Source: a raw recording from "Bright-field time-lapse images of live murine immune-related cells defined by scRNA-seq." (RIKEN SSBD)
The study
Single live mouse cells were filmed in bright field (Nikon Ti2-E, 20x objective), then isolated by an automated cell picker and profiled by single-cell RNA sequencing, which gave each cell its type. One set covers three cell lines (T cell, leukemia, hematopoietic progenitor); the other covers primary peripheral blood mononuclear cells (CD4+ T, CD8+ T and B cells).

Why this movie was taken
It is one of many single-cell recordings in a collection that pairs live images with sequencing-defined cell types, and was not chosen for any event. It shows one primary blood cell typed as CD8+ T. No treatment, stimulus or control is recorded; medium, temperature and substrate are unknown. Greyscale is transmitted light in one focal plane, with no fluorescent marker; brightness is optical contrast and depends on focus. 30 frames, 1 min apart, 0 to 29 min. The field is 32 x 32 µm, enlarged 4x (bicubic) from 100 x 100 px to 0.08 µm per pixel, so fine detail is limited. Contrast is fixed and no frames were dropped or averaged. The crop appears to be re-centred on the cell in each frame (inferred), so travel across the dish cannot be read.

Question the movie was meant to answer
What do the shape, outline and internal texture of this cell look like over 29 min, and do they change?

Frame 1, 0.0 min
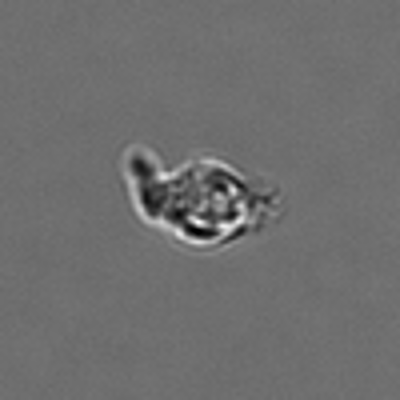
This CD8+ T cell is polarised and is deforming its cortex, rather than resting as the smooth sphere expected of a quiescent, unattached blood lymphocyte. A T cell of this kind is mostly nucleus, wrapped in a thin rim of cytoplasm with a few mitochondria and vesicles. Beneath the membrane lies an actin cortex. In migrating T cells generally, Arp2/3-driven actin assembly pushes out a front, while myosin II contracts the rear into a uropod, letting the cell crawl at several µm per minute and scan for antigen.

Here the cell is about 13 µm long with a rounded body about 7 µm wide, which probably holds the nucleus. One end carries a smooth, blunt, bent lobe with little resolved texture; the other carries fine, ragged processes. In other work the T cell front is broad and ruffling, and the uropod is a projection 3–5 µm long and up to 3 µm wide (PMC2276041). The lobe is therefore more likely a trailing uropod and the ragged end the front, although a pseudopod or bleb opposite retraction fibres would look similar, and one frame cannot establish direction. The dense, grainy interior mixes organelles, nuclear edge and refraction, so none can be identified securely.

With no stimulus recorded, the recording tests whether this polarity persists, remodels or collapses over 29 min.

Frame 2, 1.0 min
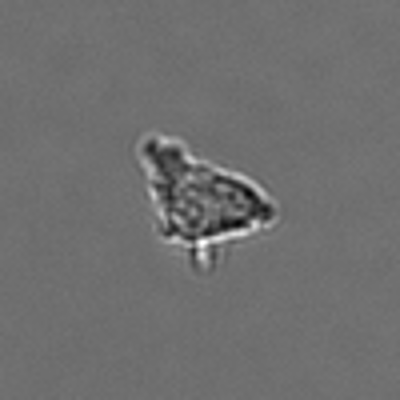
The T cell is crawling fast and has rebuilt its whole outline on the way. Judged against the fixed, faint background texture, it has moved about 13 µm in this minute, roughly one cell length, toward the end that carried the ragged processes. That makes the ragged end the front and the smooth lobe the trailing end, probably a uropod: actin assembly advances the front, while the rear is drawn along by actomyosin contraction.

The rounded body has become a wedge about 12 µm long with nearly straight sides, as expected if actomyosin tension pulls the membrane taut between a few protruding or adherent corners. The trailing lobe persists but is broader at its base, with an uneven, two-knobbed tip, which a simple spherical bleb would not explain.

At the front the ragged processes have gone and the cell tapers to a compact knob, so they were reabsorbed as the body advanced or left the focal plane. A new peg about 2 µm long projects from one flank. Its bright core suggests it lies out of focus, so it could be a bleb, a small pseudopod or a membrane fold. The interior looks more even, perhaps because the cell flattened, though a focus shift could do the same.

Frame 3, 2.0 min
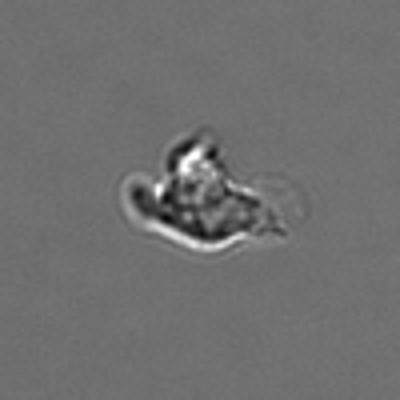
The T cell keeps crawling in the same direction, covering about 9 µm in this minute, while it protrudes from more than one place. Fine ragged processes have replaced the compact knob at its front, with a very faint, rounded veil beside them. Lying at the leading end, the veil is probably a thin actin sheet with ruffles, the usual form of a T cell front, though defocus makes its extent uncertain. The cell spans about 13 µm again.

The two-knobbed trailing end is no longer recognisable. In its place is a smooth, finger-like lobe about 2–3 µm long, still pointing backward and so probably the remodelled uropod. Across a sharp notch from it, a bulge with a bright core seems to rise out of the focal plane from one flank. It may be a lateral protrusion, or part of the old rear swung round; one-minute sampling cannot tell. The flank peg has gone, so it was short-lived or moved out of focus. The smooth, curved flank opposite the bulge is probably cortex under tension.

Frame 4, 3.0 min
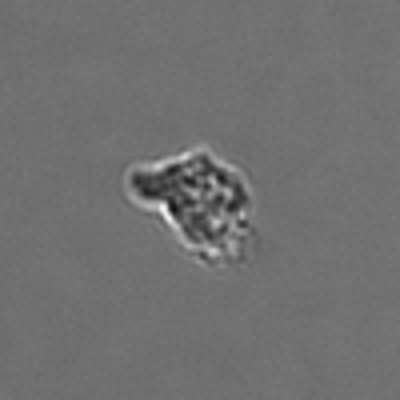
The T cell has veered by about 30° and covered about 14 µm in this minute, and its long axis now lies along the new heading with the ragged end foremost. Steering therefore kept the same front and rear rather than building a new axis. The ragged front is broader than before, with small knobs and a faint fringe, as expected of ruffling, actin-rich membrane; the separate veil is no longer visible.

The smooth lobe, still 2–3 µm long, trails and merges with the body through a wider base, as if the rear were being drawn into the body by actomyosin contraction. The bulge that seemed to rise out of focus has gone, leaving only a blunt corner, and the notch beside it has opened into a nearly straight edge. It probably retracted or was drawn in, although the cell may also have rolled or flattened.

The interior is now coarsely mottled out to the margins, consistent with organelles crowded into a flatter cell, though a focus change could also sharpen this texture.

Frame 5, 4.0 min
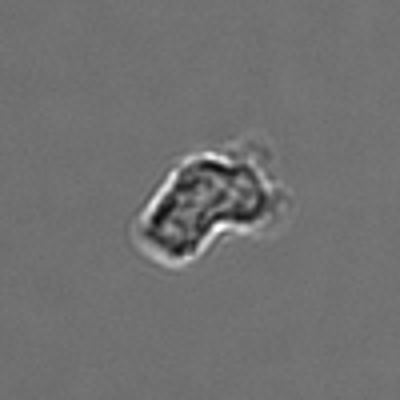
The T cell has slowed to about 5 µm in this minute and turned by roughly 75°, drawing its irregular margin into a compact, bean-shaped body about 11 µm long. The end with a rounded knob now leads. Faint, patchy membrane arcs reach about 2 µm past it, and because they lie on the advancing side they are probably thin ruffles at the front, partly out of focus, rather than a trailing uropod.

The blunt end, roughly 5 µm wide, trails. It may be the old lobe shortened and widened as the rear was pulled in, or a newly gathered rear; one-minute sampling cannot tell. An indented flank between the two ends lies on the inner side of the bean, where local actomyosin contraction may be drawing in the cortex as the body bends round the turn.

The interior has lost its coarse mottling and gained a strong dark rim, consistent with rounding up and thickening as the cell slowed, though a focus change could do the same.

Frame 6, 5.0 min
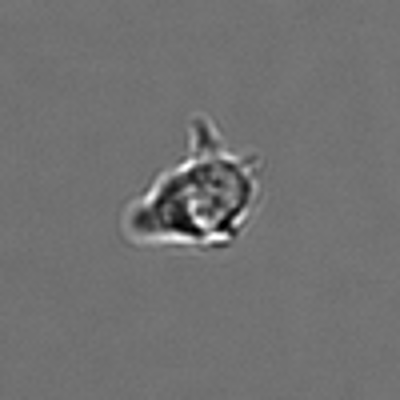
The T cell holds its new heading and moves about 6 µm in this minute, with fresh protrusions on its forward half and its rear squeezed into a tail. The broad trailing end has given way to a narrow, rounded lobe about 2 µm long, with the body tapering into it. Contraction of the rear cortex into a uropod would produce this shape. Its soft, featureless look suggests that it lies partly out of focus.

A new tapered projection about 3 µm long stands on the formerly smooth flank, off to one side of the heading. Actin assembly could push out such a pseudopod within a minute, but a membrane fold swung into view would look similar. At the leading end the faint arcs have gone and a short peg remains, perhaps a remnant of ruffles. The indented flank is now nearly straight, consistent with cortex pulled taut between corners.

The main body has become rounder, and a bright arc now curves through its interior. This could be the nuclear edge or a membrane fold, though refraction prevents a firm identification.

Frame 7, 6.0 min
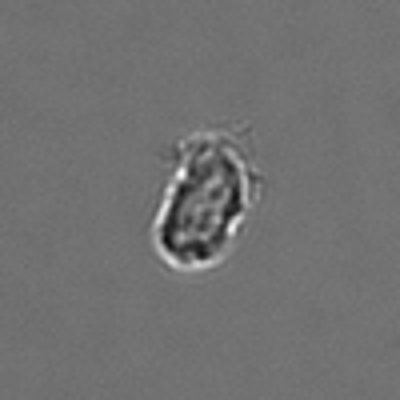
The T cell has slowed to about 3 µm in this minute and resolved its protrusions into a single long axis, forming an oval about 11 µm long and 6 µm wide with two unlike ends. The ragged end leads. It carries short, fine processes and a faint fringe reaching partway down one flank, which on the advancing side are more likely small ruffles and filopodia than retraction fibres.

The broad, smooth end trails, with a continuous rim, as expected of a rear cortex under even tension. The narrow tail of a minute ago has gone, probably pulled into the body by actomyosin contraction. The tapered projection is also no longer distinct; it may have widened into the ragged front, or been withdrawn. A small notch on the fringed flank, nearer the smooth end, may mark local contraction or a membrane fold.

The bright internal arc has given way to finer mottling, so it was more likely a passing fold or refraction than a stable nuclear edge.

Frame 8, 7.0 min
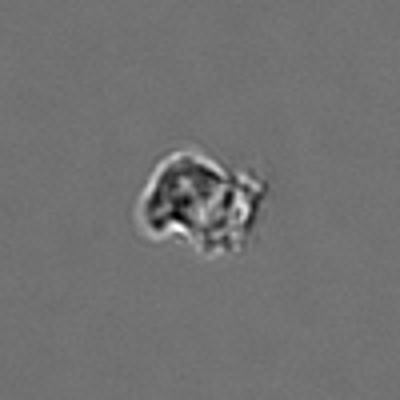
The T cell keeps its ragged front and smooth rear while it bends round a turn, so its polarity outlasts any particular outline. It moved about 5 µm in this minute, veering by roughly 25°, and the axis between its two ends has swung by about 60°. The 11 µm oval is now a hooked body roughly as long but 8–9 µm across at its widest.

The ragged front has spread into a broad, knobbed face 5–6 µm wide, with bright folds inside it, and it points almost exactly along the direction of travel. This fits a ruffling, actin-driven leading edge.

The notch still lies on the same side between the two ends, and is now a deep, bright-edged concavity with a blunt lobe about 2 µm wide behind it. Local actomyosin contraction could have drawn the cortex in as the rear swung into line behind the new front, or the lobe may have curled as the body bent. A passive fold from rolling is also possible.

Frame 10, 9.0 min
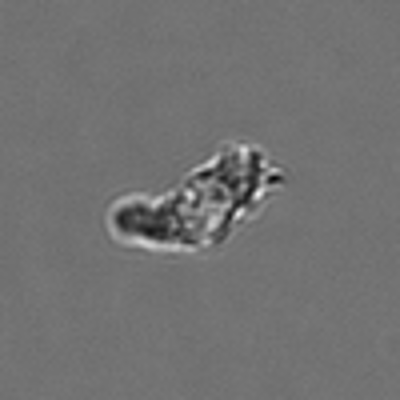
The T cell nearly paused, gathered itself and then stretched out again, moving only about 3 µm up to 8 min and about 9 µm in the next minute. At 8 min the hook and its concavity had gone. In their place was a round body about 7 µm wide with an even rim, as expected of cortex under uniform tension. A faint, granular cap about 3 µm deep and a bright peg remained, with the cap on the advancing side. The front had therefore not been lost; it was probably a thin or raised sheet out of focus, so the cell was less fully rounded than its sharp outline suggests.

By 9 min the cell is about 14 µm long, its longest so far. The end with short, fine prongs leads, so these are probably filopodia or ruffles rather than retraction fibres. A blunt lobe about 3 µm wide trails from the smooth end, with little granular texture, while granules crowd the middle. Its trailing position and width fit a uropod (up to 3 µm wide in other work, PMC2276041), drawn out as the body pulled away from it; the even look may reflect focus rather than a lack of organelles.

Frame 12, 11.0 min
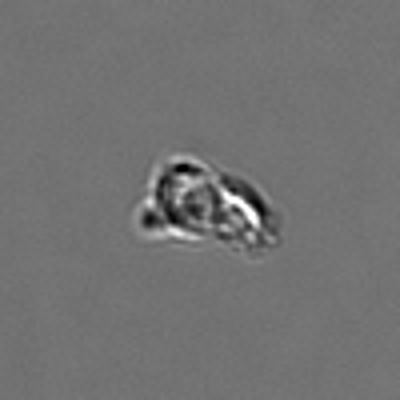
The T cell is drawing in its trailing lobe while its front swings toward a new heading. It covered about 8 µm and then 6 µm in these two minutes along one line. By 10 min the rear lobe had shortened and narrowed at its base, and by 11 min only a knob about 2 µm across remains beside the body. Actomyosin contraction probably retracted it as the body advanced, the normal fate of a uropod between extensions.

The leading end acquired a faint veil at 10 min, then a broad flap about 5 µm long with a sharp bright crease and a ragged tip. Because it lies ahead, it is probably a folded, ruffling actin sheet, not a uropod seen side-on, and front and rear have kept their places. The flap points about 40° away from the path just travelled, so the cell is bending and the front may be steering it, although a roll of the body could tilt the flap in the same way.

Between the two, the body has rounded to about 6 µm, with ring-like texture that could be the nucleus or refraction.

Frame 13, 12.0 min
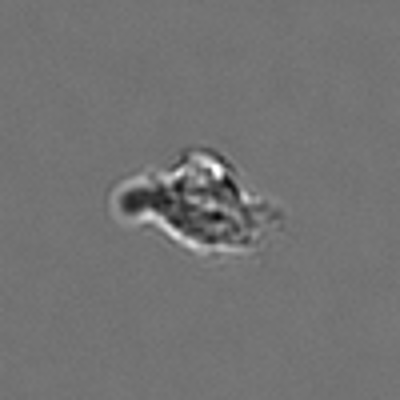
The T cell has turned by about 40° into the direction its flap pointed, moving about 10 µm in this minute, so the front steered and the rest of the cell followed. The flap itself has gone, leaving faint, ragged processes 2–3 µm long at the leading end. Its membrane was probably absorbed as cytoplasm flowed into it, and the body is now a broad, coarsely mottled wedge, although rolling could have hidden a fold.

The knob at the rear is now a blunt lobe about 4 µm long, joined to the body by a wide base. A uropod lengthens like this if the body advances faster than the rear is pulled in, for instance because of a lingering attachment; cytoplasm squeezed backward by cortical contraction could add to it. The earlier shortening and this extension therefore fit a cycle of rear retraction and stretch, or partly the lobe tilting in and out of view.

The ring-like texture has gone, so it was not a dependable nuclear outline.

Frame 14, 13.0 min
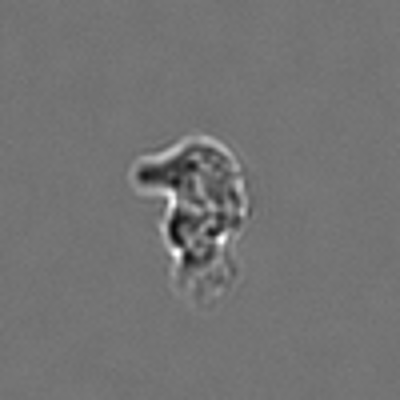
The T cell has made another fast step, about 12 µm in this minute, and its front is now swinging away from the line of travel, leaving its two unlike ends roughly at right angles. At its far end the body gives way to a faint, streaked veil about 4 µm long and 5 µm wide, which points about 55° off the path just taken. The fine leading processes may have swung round and spread into this sheet, or been withdrawn as a new one formed. Coarse granules stop at its base, as expected of thin, actin-rich membrane that excludes organelles. The body narrows there, perhaps through local actomyosin contraction.

The smooth lobe still points backward. It is narrower, about 2 µm wide and 3 µm long, with a sharp corner where it meets the body, and its persistence through steps and turns fits a uropod better than a short-lived bleb. The body has lengthened to about 10 µm and bends between the two, as it would if the front changed direction before the rear did.

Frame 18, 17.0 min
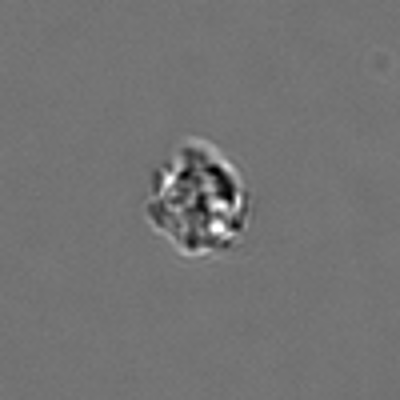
The T cell followed its veil into a turn and then came almost to a stop as its long axis collapsed. It moved about 8 µm in each of the first three minutes, in the general direction the veil had pointed, which supports the veil as the working front. At 14 min it was about 14 µm long, its smooth lobe broad and trailing; the veil had given way to a narrow, ragged leading tip, with fine processes on one flank.

By 15 min the trailing lobe was a knob about 2 µm across and the body had a waist, possibly a local actomyosin constriction. By 16 min the cell was a compact block with a ragged fringe along one flank and the leading end, probably because cortical contraction outpaced protrusion. Movement then fell to about 3 µm in the last minute.

Now the cell is about 8 by 9 µm with no clear front or rear. Small lobes around much of its margin could be ruffles, blebs or folds of slack membrane. The strong bright and dark interior patches fit a thicker, folded cell, although tilting or defocus could contribute.

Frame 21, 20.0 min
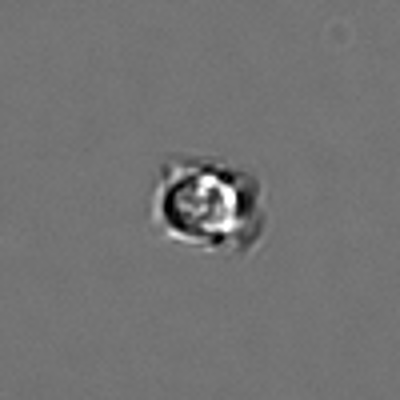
The T cell has all but stopped, moving only about 3, 1 and 2 µm in these three minutes while it stays compact. Compaction and loss of movement go together here, as expected if contraction gathers the cortex and no protrusion gains a hold. In other mouse and human T cells, spontaneous pauses accompany brief calcium signals (PMC5747518); nothing here reports calcium.

By 18 min the slack lobes had been smoothed into an oval about 6 µm wide, with a mottled, knobbed extension about 3 µm long on the side of the small remaining advance, so it may be a residual front rather than a tail.

At 19 min the cell was two-lobed, with a waist between halves of opposite contrast. The halves probably lay at different heights, through tilting or a local cortical constriction. Cytokinesis is unlikely, because the waist is gone a minute later.

Now the body is an oval about 6 µm across with a strong dark rim and an internal bright crescent, probably refraction from a thicker cell. Beside the crescent, a faint veil reaches about 2 µm outward, and a small peg sits at the opposite corner. The veil could be a new actin ruffle, but with so little movement no front can be assigned.

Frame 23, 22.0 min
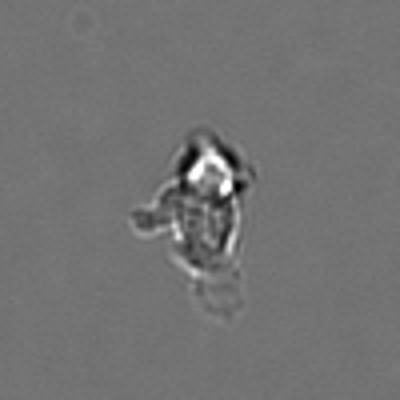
The T cell has started crawling again, covering about 12 µm and then 9 µm in two minutes, so the compact state was a pause. It set off toward the side where a faint veil had spread at 20 min, consistent with that veil having been a new front.

By 21 min the body was still about 6 µm across, but a small knob stood on the trailing side and a ragged, granular flap about 4 µm long had spread ahead and to one side. The cell then turned about 45° to follow the flap, as if this protrusion steered it.

Now the cell is about 15 µm long including its faint end. A smooth, finger-like lobe, roughly 2 µm wide and 3 µm long, juts backward from one flank; it is probably the knob drawn out as a uropod. A pale veil lies at one end, about a right angle from the last heading. Its lack of dense granules fits thin, ruffling membrane, perhaps a front being built in a new direction.

The other end is a narrow cap with strong contrast, which probably sits higher than the flatter, mottled middle. The cell may therefore be only partly settled on the substrate.

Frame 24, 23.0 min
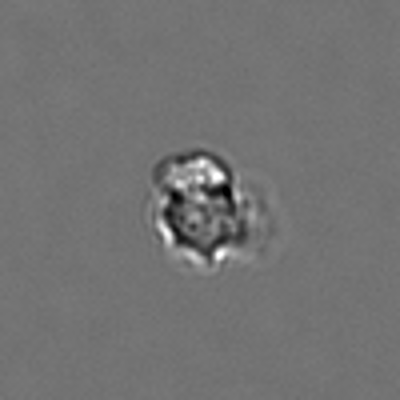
The T cell has turned by nearly a right angle and moved about 9 µm in the direction its pale veil pointed, so the veil was the new front and the cell body has advanced into the space it covered. In doing so it shortened from about 15 µm to a compact body roughly 9 µm long and 7 µm wide. The veil is no longer distinct, probably filled or overrun by cytoplasm; the leading end is a short point between two shallow concavities, as expected where cortex under tension is pulled in around a small attachment or fold.

The finger-like lobe has gone from the flank. Actomyosin contraction probably drew this trailing piece back, although it may survive as the smooth, granule-poor shoulder bulging beside the cap, if the cell turned. Faint arcs now reach about 3 µm from one flank; they could be a new ruffle, but their ring-like form suggests membrane well out of focus.

The high-contrast cap persists at the trailing end and has broadened to about 6 µm, with a dark band separating it from the mottled body. This supports a cell lying at two heights, perhaps with its rear lifted or constricted from the front.

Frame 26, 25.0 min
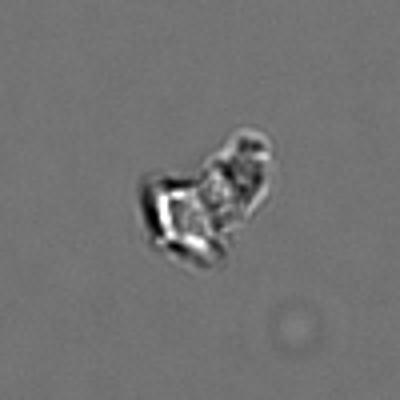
The T cell re-extended and then shifted its bulk into a broad leading end, while crawling at a moderate 4–5 µm per minute and veering by about 45°. By 24 min it was a wedge about 13 µm long, with a broad base and a spiky, ragged corner in front and a smooth tip 3–4 µm wide trailing, the same arrangement as in its earlier steps. The high-contrast cap had vanished and texture was visible throughout, so the cell probably levelled or flattened.

By 25 min the ragged corner had become a smooth, angular lobe 6–7 µm across, edged by strong light-dark bands that suggest thick cytoplasm with a steep margin. The cell moved toward this lobe, so a front can for a time be smooth and thick rather than thin and ragged. The tip persists behind it on a grainy arm about 4–5 µm wide, bent at its junction with the lobe. Actomyosin contraction there could be driving cytoplasm forward into the lobe, as a contracting rear would.

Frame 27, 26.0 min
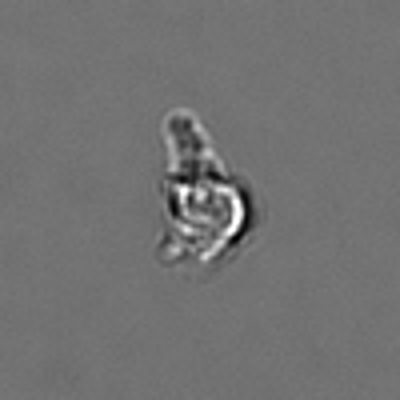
The T cell has turned by about 85° and moved about 13 µm in this minute, and its arm has swung by roughly 60° relative to the broad lobe so that it again lies behind. The two-part shape is therefore a front and a trailing uropod that realign when the cell steers. The lobe is now a rounded body about 7 µm wide, and its angular corners have become a strong curved rim, as expected if cytoplasm filled it and cortical tension smoothed it.

The arm tapers over about 5 µm to a smooth tip 2–3 µm wide, close to the size of uropods in other work (PMC2276041). It holds a row of dark granules, probably organelles; in migrating T cells generally, mitochondria gather in the uropod (PMC3428288).

A sharp transverse edge at the junction may mark an actomyosin constriction, or simply a step in height. On the leading side, the rim is interrupted and a peg about 2 µm long projects, perhaps a small new protrusion or a fold.

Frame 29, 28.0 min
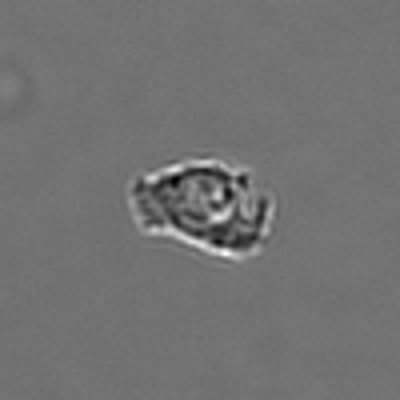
The T cell made its fastest step, about 16 µm by 27 min, then slowed to about 3 µm in the next minute while it rebuilt its outline along the same heading. During the fast step the trailing arm was reduced to a knob about 2 µm across on a short neck, still behind the body. This is probably actomyosin-driven retraction of the uropod, by which a crawling T cell brings up its rear, so losing the arm need not mean losing polarity. A creased flap about 3 µm long had appeared beside the knob, and the rounded body had become coarsely granular; rolling could have rearranged some of these parts.

By 28 min the knob and flap are gone, and the cell is a wedge about 12 µm long with continuous, taut flanks, as expected under cortical actomyosin tension. The broad, notched end leads and is perhaps ruffling or folding; the blunt, faintly textured end trails. A ring and crescent in the middle could outline the nucleus, but similar features proved transient.

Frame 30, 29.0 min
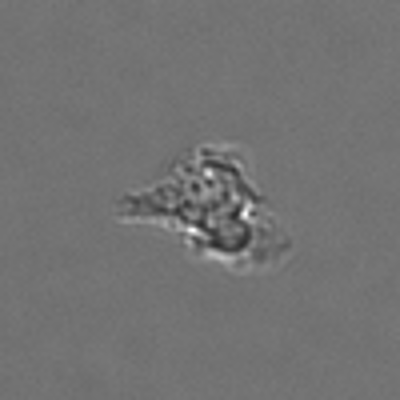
The T cell ends the recording crawling about 11 µm in the last minute with its front and rear clearly drawn apart. The notched end leads and has opened into a broad face carrying a smooth lobe about 3 µm wide. A faint veil reaches about 3 µm beyond it, probably a thin actin sheet at the leading edge, although defocused membrane could look alike. The blunt end trails and has been drawn out into a thin arm about 5 µm long, probably by actomyosin contraction or drag on an attachment as the body pulled away.

The bright rim has weakened and dark granules fill the middle, as expected of a flatter cell, or a focus shift. The ring and crescent have vanished, so they did not reliably outline the nucleus.

Across 29 min, the cell crawled about 220 µm and ended about 170 µm from its start. It repeatedly remodelled its cortex and organelle-rich interior, yet when it was moving well a ragged or broad end usually led and a smooth, narrower one trailed. No outline lasted, but polarity survived most turns and returned after the pause.

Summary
A CD8+ T cell crawls by balancing actin assembly, which pushes out a front, against myosin-driven contraction, which draws up the rear, or uropod. Judged against the fixed background texture, this cell crawled about 220 µm in 29 min and ended about 170 µm from its start, at a median of 7–8 µm per minute. When it was clearly polarised, a ragged, veiled or broad end led and a smooth lobe 2–3 µm wide trailed, as expected of a ruffling front and a uropod. It moved fast at 0–3 min (9–14 µm per minute), slowed and turned at 3–8 min, and sped up to 13 min. Veils and flaps often pointed where it went next (11, 13, 20, 21 and 22 min), and the rear lobe shortened, stretched and swung into line behind. At 16–20 min the cell compacted and nearly stopped, at 1–3 µm per minute. It restarted after 20 min, turned sharply several times, and made its largest step, about 16 µm, at 26–27 min. Actin and myosin roles are inferred, since neither was labelled.

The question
The movie answers the question clearly for outline and only partly for texture. Shape changed almost every minute, between compact bodies (17, 20, 23 min; at 8 min a round body with a faint leading cap) and extended forms about 12–15 µm long (0, 9, 14, 22, 24, 28–29 min). The margin carried smooth trailing lobes (0, 12, 22 min), ragged leading processes (0, 12 min) and faint veils (13, 22, 29 min). Texture shifted between coarse mottling (3, 12 min), bright arcs or crescents (5, 20 min) and dark granules (26, 29 min), but tilt, thickness and focus alter these patterns, and no nucleus or organelle could be identified securely. No lasting trend or division was seen. Other CD8+ T cells in the collection stayed round, so this motile cell cannot represent its type.

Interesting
1. Front and rear kept their character through most turns: the ragged or broad end led and the smooth one trailed, and a CD4+ T cell in the collection behaved alike. A trailing organelle such as the centrosome may hold the axis; in migrating T cells it sits in the uropod (PMC4386920). Confidence is high for the leading and trailing ends, low for the cause. Filming labelled actin, myosin and centrosome every few seconds would test this.

2. The cell paused for about four minutes while compact, then restarted, without a recorded stimulus. Run-and-stop migration is known in other T cells (PMC9090490), and spontaneous calcium signals accompany pauses (PMC5747518). Confidence is high for the pause, low for its cause; across the whole movie, speed did not clearly follow elongation. A calcium reporter, with and without Orai1 or myosin inhibition, would separate signalling from lost adhesion. Passive drift can carry a round cell in this collection, but sharp turns and a near-stop argue against it here.

3. A high-contrast trailing cap beside a flatter, mottled body (22–23 min) and opposite-contrast halves (19 min) suggest that the cell lay at two heights, perhaps only partly attached. Confidence is low to moderate, because refraction could contribute. Membrane-labelled z-stacks combined with interference reflection microscopy would map height and contact.

